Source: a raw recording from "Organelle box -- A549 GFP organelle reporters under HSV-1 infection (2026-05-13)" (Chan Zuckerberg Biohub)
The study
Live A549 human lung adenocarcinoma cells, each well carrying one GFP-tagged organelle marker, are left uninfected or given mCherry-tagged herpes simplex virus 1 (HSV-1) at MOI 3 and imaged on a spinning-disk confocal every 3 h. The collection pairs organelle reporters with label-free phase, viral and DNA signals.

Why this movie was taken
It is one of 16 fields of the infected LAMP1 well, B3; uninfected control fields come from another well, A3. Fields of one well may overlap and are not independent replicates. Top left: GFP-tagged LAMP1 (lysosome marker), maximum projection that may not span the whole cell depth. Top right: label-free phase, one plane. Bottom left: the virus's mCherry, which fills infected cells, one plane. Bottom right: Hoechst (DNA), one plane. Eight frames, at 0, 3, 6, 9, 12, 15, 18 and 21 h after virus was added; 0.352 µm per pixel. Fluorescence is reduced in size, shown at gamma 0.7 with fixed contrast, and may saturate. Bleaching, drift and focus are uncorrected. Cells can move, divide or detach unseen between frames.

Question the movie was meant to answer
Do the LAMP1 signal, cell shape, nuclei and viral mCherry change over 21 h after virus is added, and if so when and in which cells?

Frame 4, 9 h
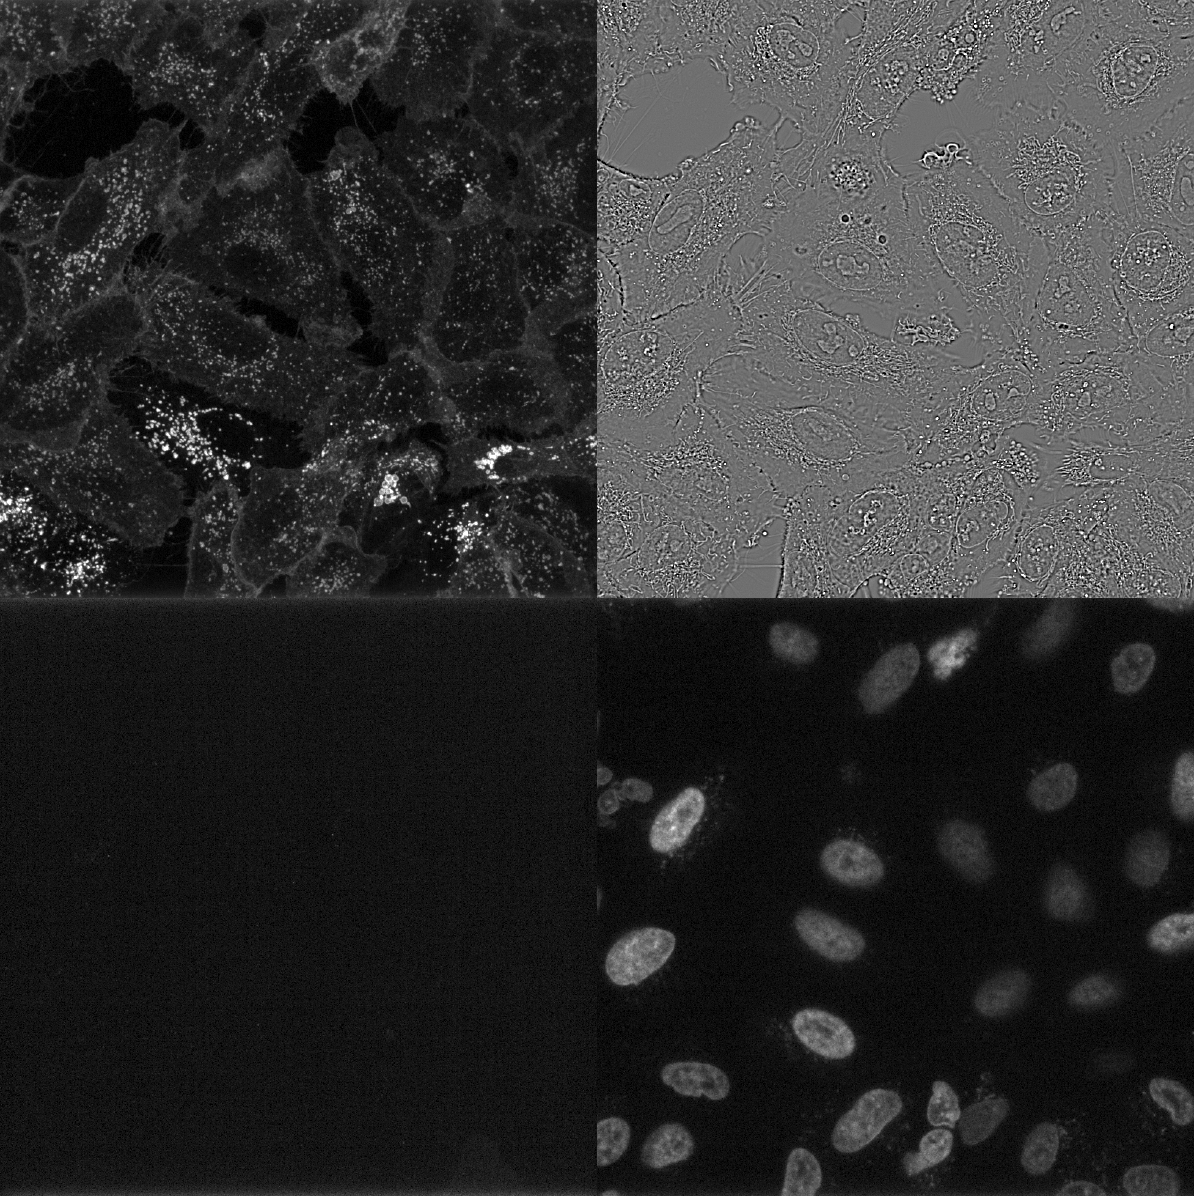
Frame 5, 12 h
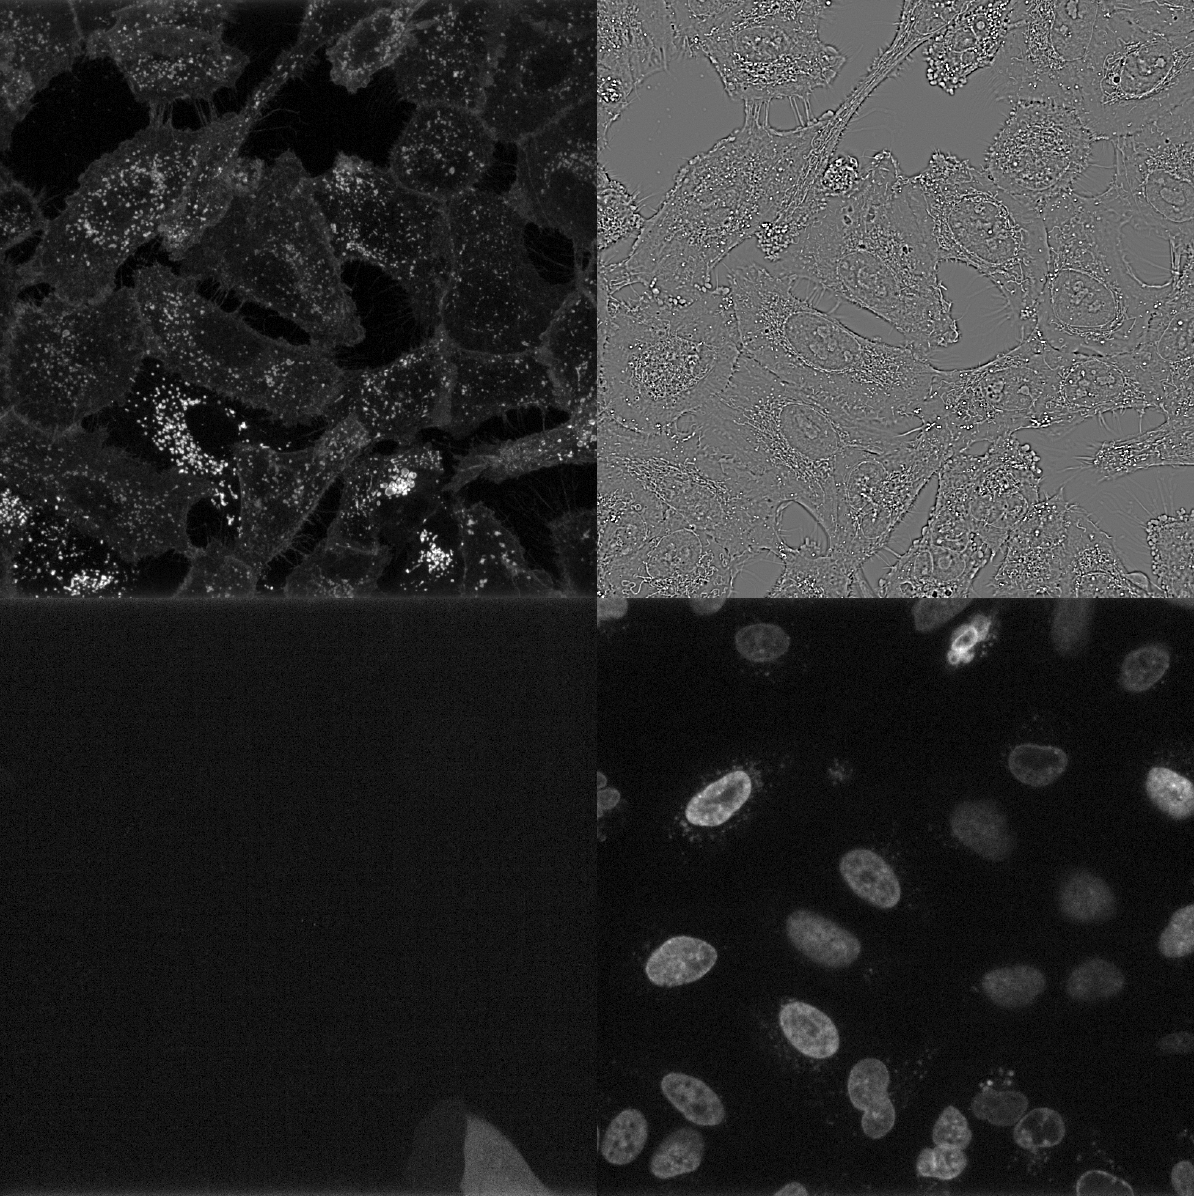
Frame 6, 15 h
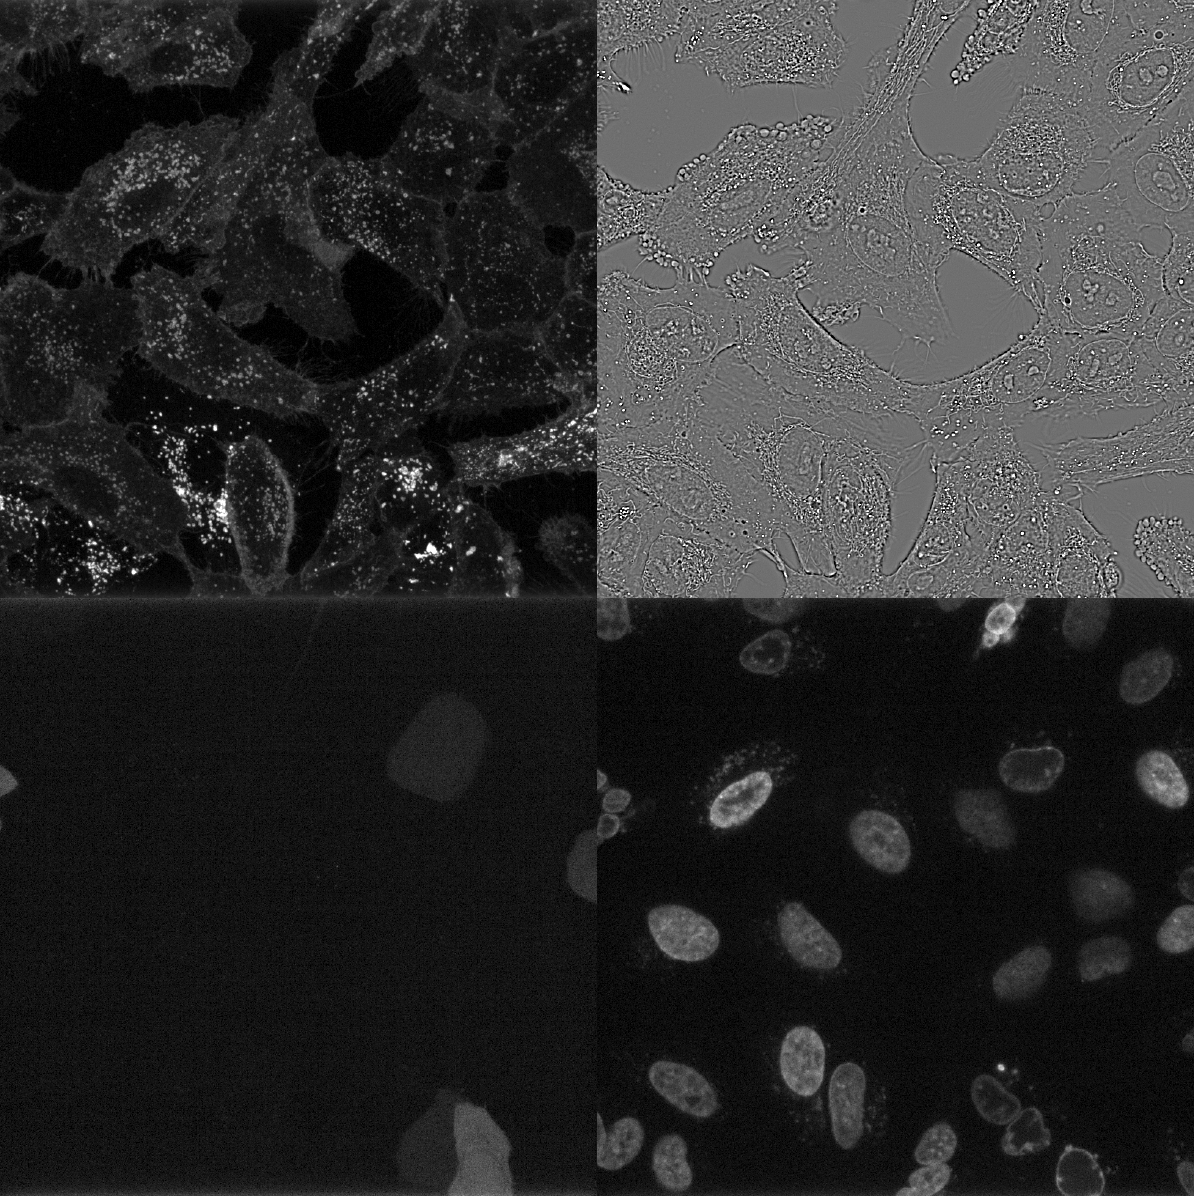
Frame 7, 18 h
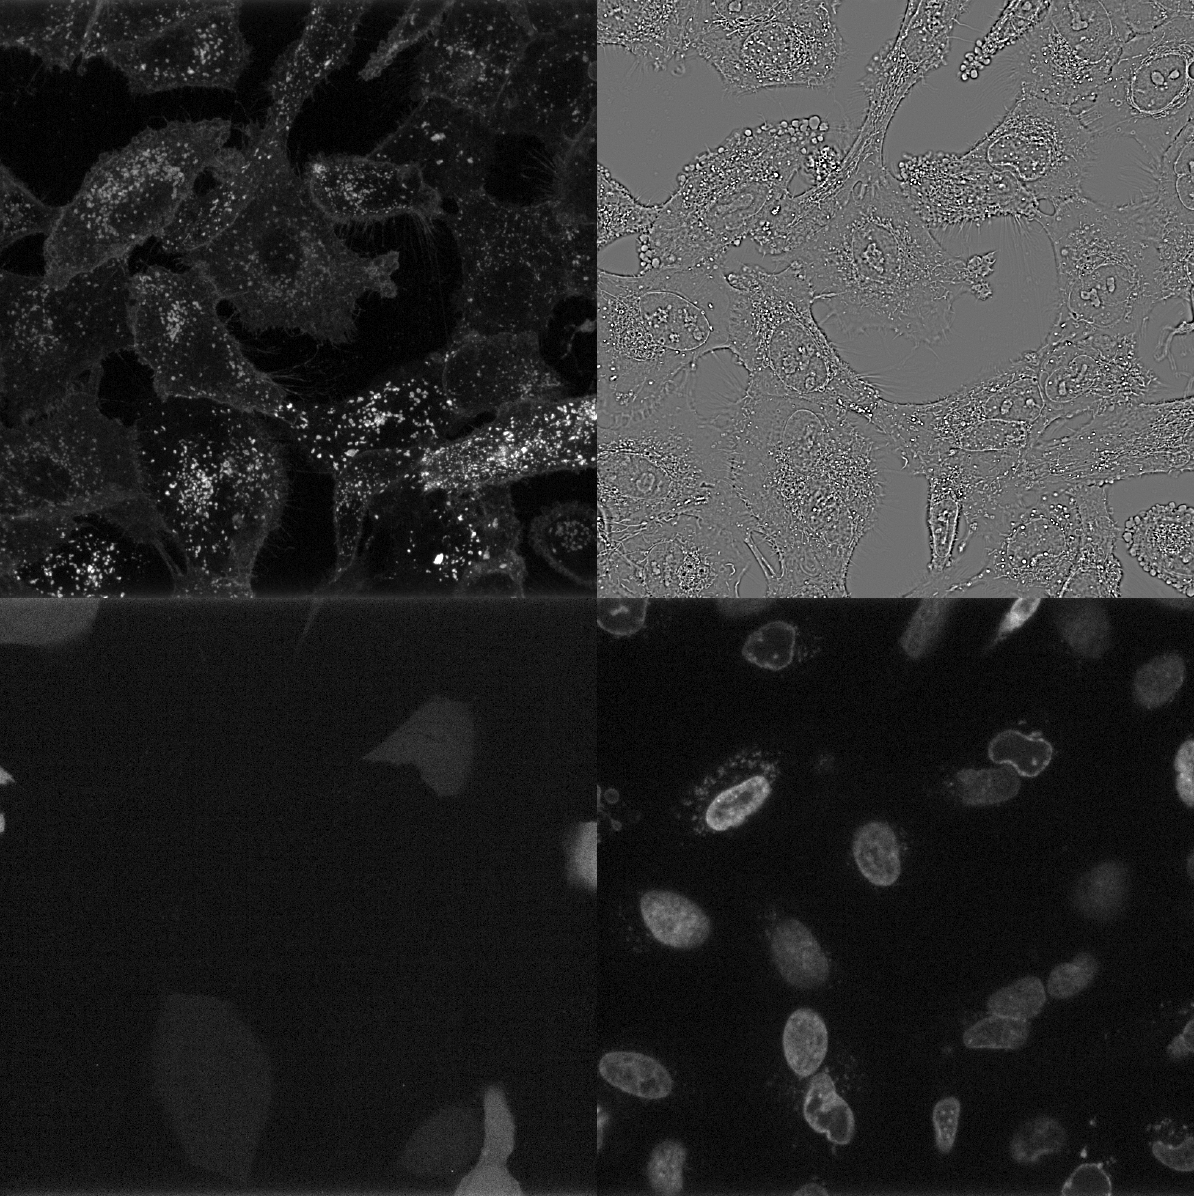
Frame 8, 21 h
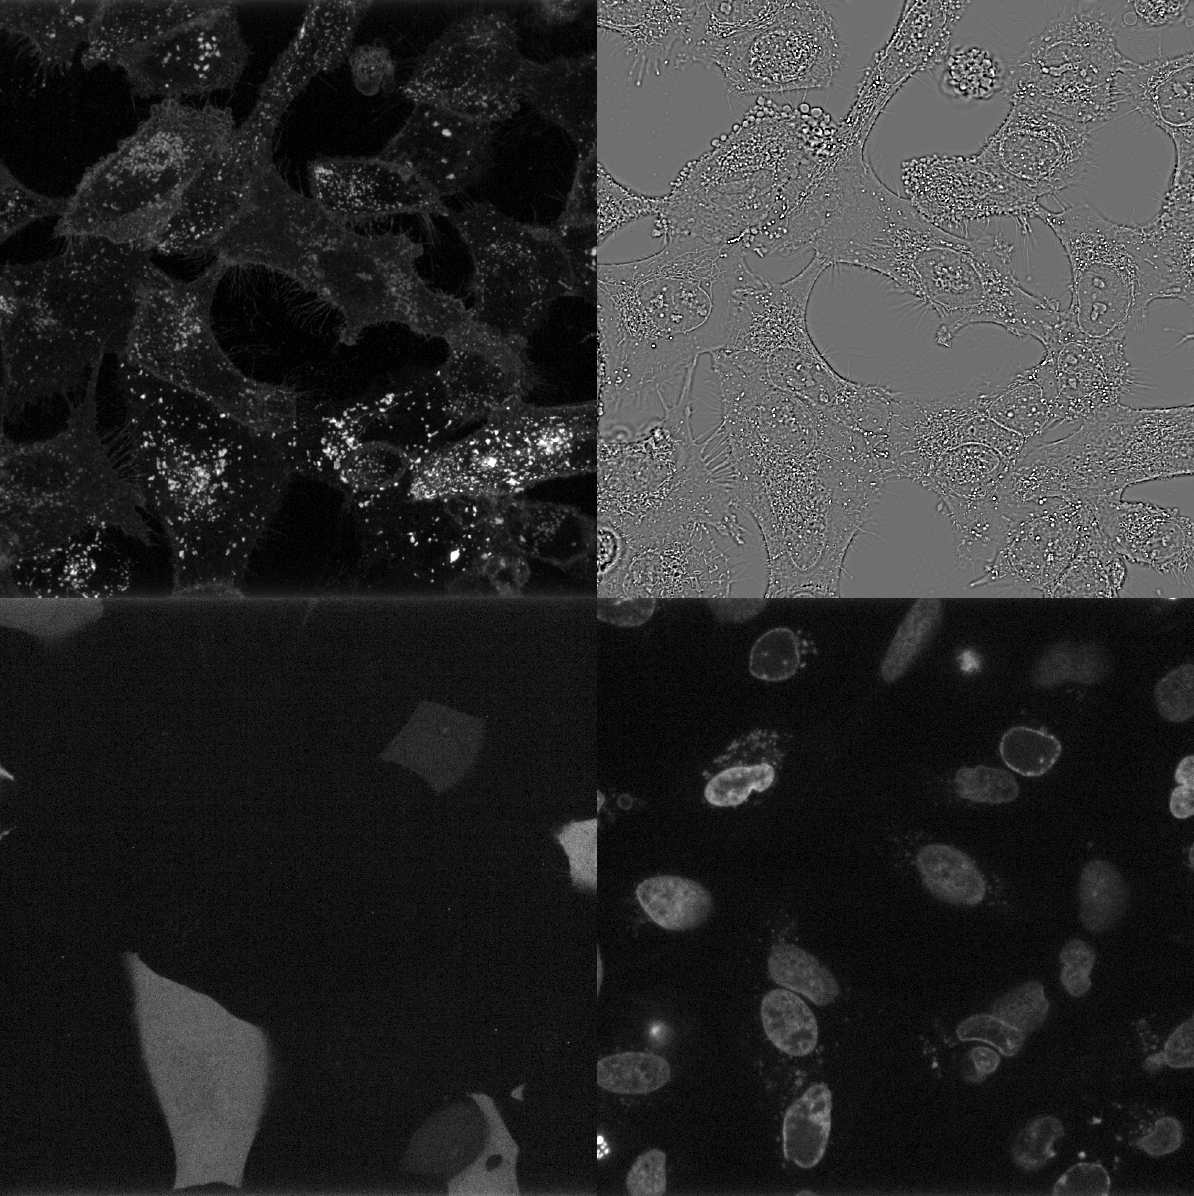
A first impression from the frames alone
A nucleus remodelled as in infection stays without viral mCherry for at least 6 h. Seen: the nucleus is almost even at 12 h, has a Hoechst rim and dim interior at 15 h, and hollows further by 18-21 h, while its cell shows no mCherry. In the upper-right cell a similar rim and a first mCherry trace appear together at 12 h. Its LAMP1 also collects into fewer, larger puncta, as in the upper-right cell. Established: HSV-1 replication compartments push host chromatin to the nuclear edge. Inference: this cell may replicate viral DNA but express the reporter poorly, because of reporter loss, a defective genome, or a late or shut-off promoter. If so, mCherry undercounts infection, and some cells scored as bystanders are infected. A non-viral chromatin change is not excluded.

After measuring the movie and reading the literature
Infected-looking nuclei with no detectable virus reporter
In the herpesvirus-treated well, two cells kept hollowed-out, infected-looking nuclei from 15 to 21 h with no lasting detectable red viral reporter, so the reporter may miss some infected cells, but infection itself was not tested and late expression remains possible.

No test here shows virus in these cells: antigen or genome staining, a replication inhibitor and later frames are all missing. What follows is nuclear shape and reporter level.

In HSV-1 infection the growing viral replication compartment squeezes host chromatin to the nuclear rim (PMC6832731). The first reader noticed such a nucleus without the virus's mCherry.

The observation holds. From 9 to 15 h interior Hoechst falls about threefold, the rim/interior ratio rises from 0.79 to 2.24 and then 2.7, and the nucleus enlarges. Over the nucleus, mCherry stays within 1 SD of dark regions on the same rows from 12 to 21 h. The upper-right cell gains its first trace and its rim together at 12 h, and exceeds 9 units from 15 h. One measurement goes against complete absence: the target's cytoplasm at 15 h is +0.63, above all 73 null discs, but it returns to 0.00 at 18 h and is within noise at 21 h. The limit is roughly 5-8% of a dim positive cell.

Across four infected fields at 15-21 h, 25 of 201 nucleus-frames are strongly hollow; 17 are mCherry-positive, one is borderline and 7 are negative. The 7 come from three cells, among about 14 by position. Two, the target and one in B_3_5, stay negative in all three frames. None of 112 control nucleus-frames is as hollow. This is one infected and one control well, so there is no independent replicate. The readouts also part the other way: half of mCherry-positive nucleus-frames (37 of 74) are not scored hollow.

The best reading, inferred, is infection with little or no reporter. A non-viral change is less likely because the nucleus enlarges, the cell stays spread and controls lack the phenotype, though an effect on bystanders is not excluded. The cause is open, and delay is the leading candidate: a B_3_3 nucleus with a rim and no mCherry at 15-18 h lies in an mCherry area at 21 h, possibly through fusion or overlap. Hoechst and mCherry are single planes, so projection cannot explain the result. LAMP1 puncta become fewer in both cells but clearly larger only in the target, mainly at 21 h.

The record has no paper. The nearest known result is that ICP4-YFP-negative exposed cells can carry viral transcripts (PMC6570482). What is left is two live-followed cells with marginated chromatin and no lasting reporter; I found no such report in a small search. The practical point is modest: score Hoechst shape beside mCherry.

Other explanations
1. Late or weak reporter (about 45%, a form of the main explanation). For: a B_3_3 nucleus with a rim and no mCherry at 15-18 h (-0.16, +0.26) lies in an mCherry area at 21 h (+44.8). Two nuclei share that area, so fusion or overlap may explain it, and identity across 3 h gaps is uncertain. mCherry onset in the main field spans 9 to 18 h. The target's 15 h cytoplasm is +0.63. Against: no rise over the next 6 h, while the upper-right cell rose about tenfold in 3 h.

2. Reporter-less, silenced or defective genomes (about 30%, also a form of it). For: two cells stay dark. Against: nothing tests it directly.

3. Non-viral chromatin change, for example stress or early apoptosis, or a bystander effect (about 20%). For: peripheral condensation also marks preapoptotic shrinkage (PMC6832731). Against: the nucleus enlarges and the cell stays spread; none in two control fields. A bystander effect confined to the infected well is not excluded.

4. Imaging artefact (about 5%). Hoechst and mCherry are single planes, so the GFP projection and averaging cannot create the rim or hide the reporter. A single plane could mislead about hollowness, but three successive frames agree and the nucleus is sharp. Background sits above black (median about 20 grey levels), so mCherry was not clipped away; 8-bit display scaling limits sensitivity. Row-matched nulls handle the bright edge.

5. Reporter leaked away (<5%): the nucleus was never positive from 12 h on, and no mCherry is visible earlier.

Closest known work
Nearest: PMC6570482 (opened, passages). At MOI 2, 45% of exposed fibroblasts were ICP4-YFP-negative though the vast majority of exposed cells carried some viral transcripts, read as abortive infection. Same: a reporter misses virus-exposed cells. Different: no marginated nuclei in reporter-negative cells in the passages read. Left as new: two cells followed live whose chromatin marginates without lasting reporter.
- PMC6832731 (opened, passages): replication-compartment growth pushes Hoechst-stained chromatin to the edge in EYFP-ICP4-infected Vero cells. Same nuclear phenotype; reporter present.
- PMC10901367 (opened, passages): only 2.6-6.5% of YFP-positive neurons become late-mCherry-VP26-positive at low dose; infected but FP-negative neurons are raised as a possibility. No chromatin readout in the passages read.
- PMC5977213 (opened, one passage): 70% non-fluorescent progeny when parental virus is co-inoculated. Relevant to reporter-less virus; parent was added on purpose.
- PMC10374626 (opened, passages): single-cell heterogeneity including low-expressing abortive infection.
- PMC5138200 (opened, mostly abstract returned): few genomes start expression per cell.
- PMC5378911 and PMC7948757 (not opened, search abstracts only): chromatin marginalisation; dual-reporter staging.

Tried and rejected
- Rim >1.35 as an automatic infection call: rejected. It passes debris and mild nuclei (3 of 112 control nucleus-frames) and misses half of mCherry-positive nucleus-frames (37 of 74). Of 123 nucleus-frames with mCherry <0.5, 9 pass.
- Main-field lower-right nucleus (rim 2.9 at 15 h; mCherry +0.51, +0.68, +0.29, SD 0.32-0.49): not counted, borderline signal and uncertain tracking.
- B_3_5 (331,541), rim 1.4, textured interior: not counted.
- B_3_3 (304,415): counted as transient, not as a lasting case.
- First cytoplasm test lacked row correction; rerun with it, and the 15 h excess remained.
- A claim about prevalence, dose or promoter: data inadequate (4 of 16 infected fields opened, one well).

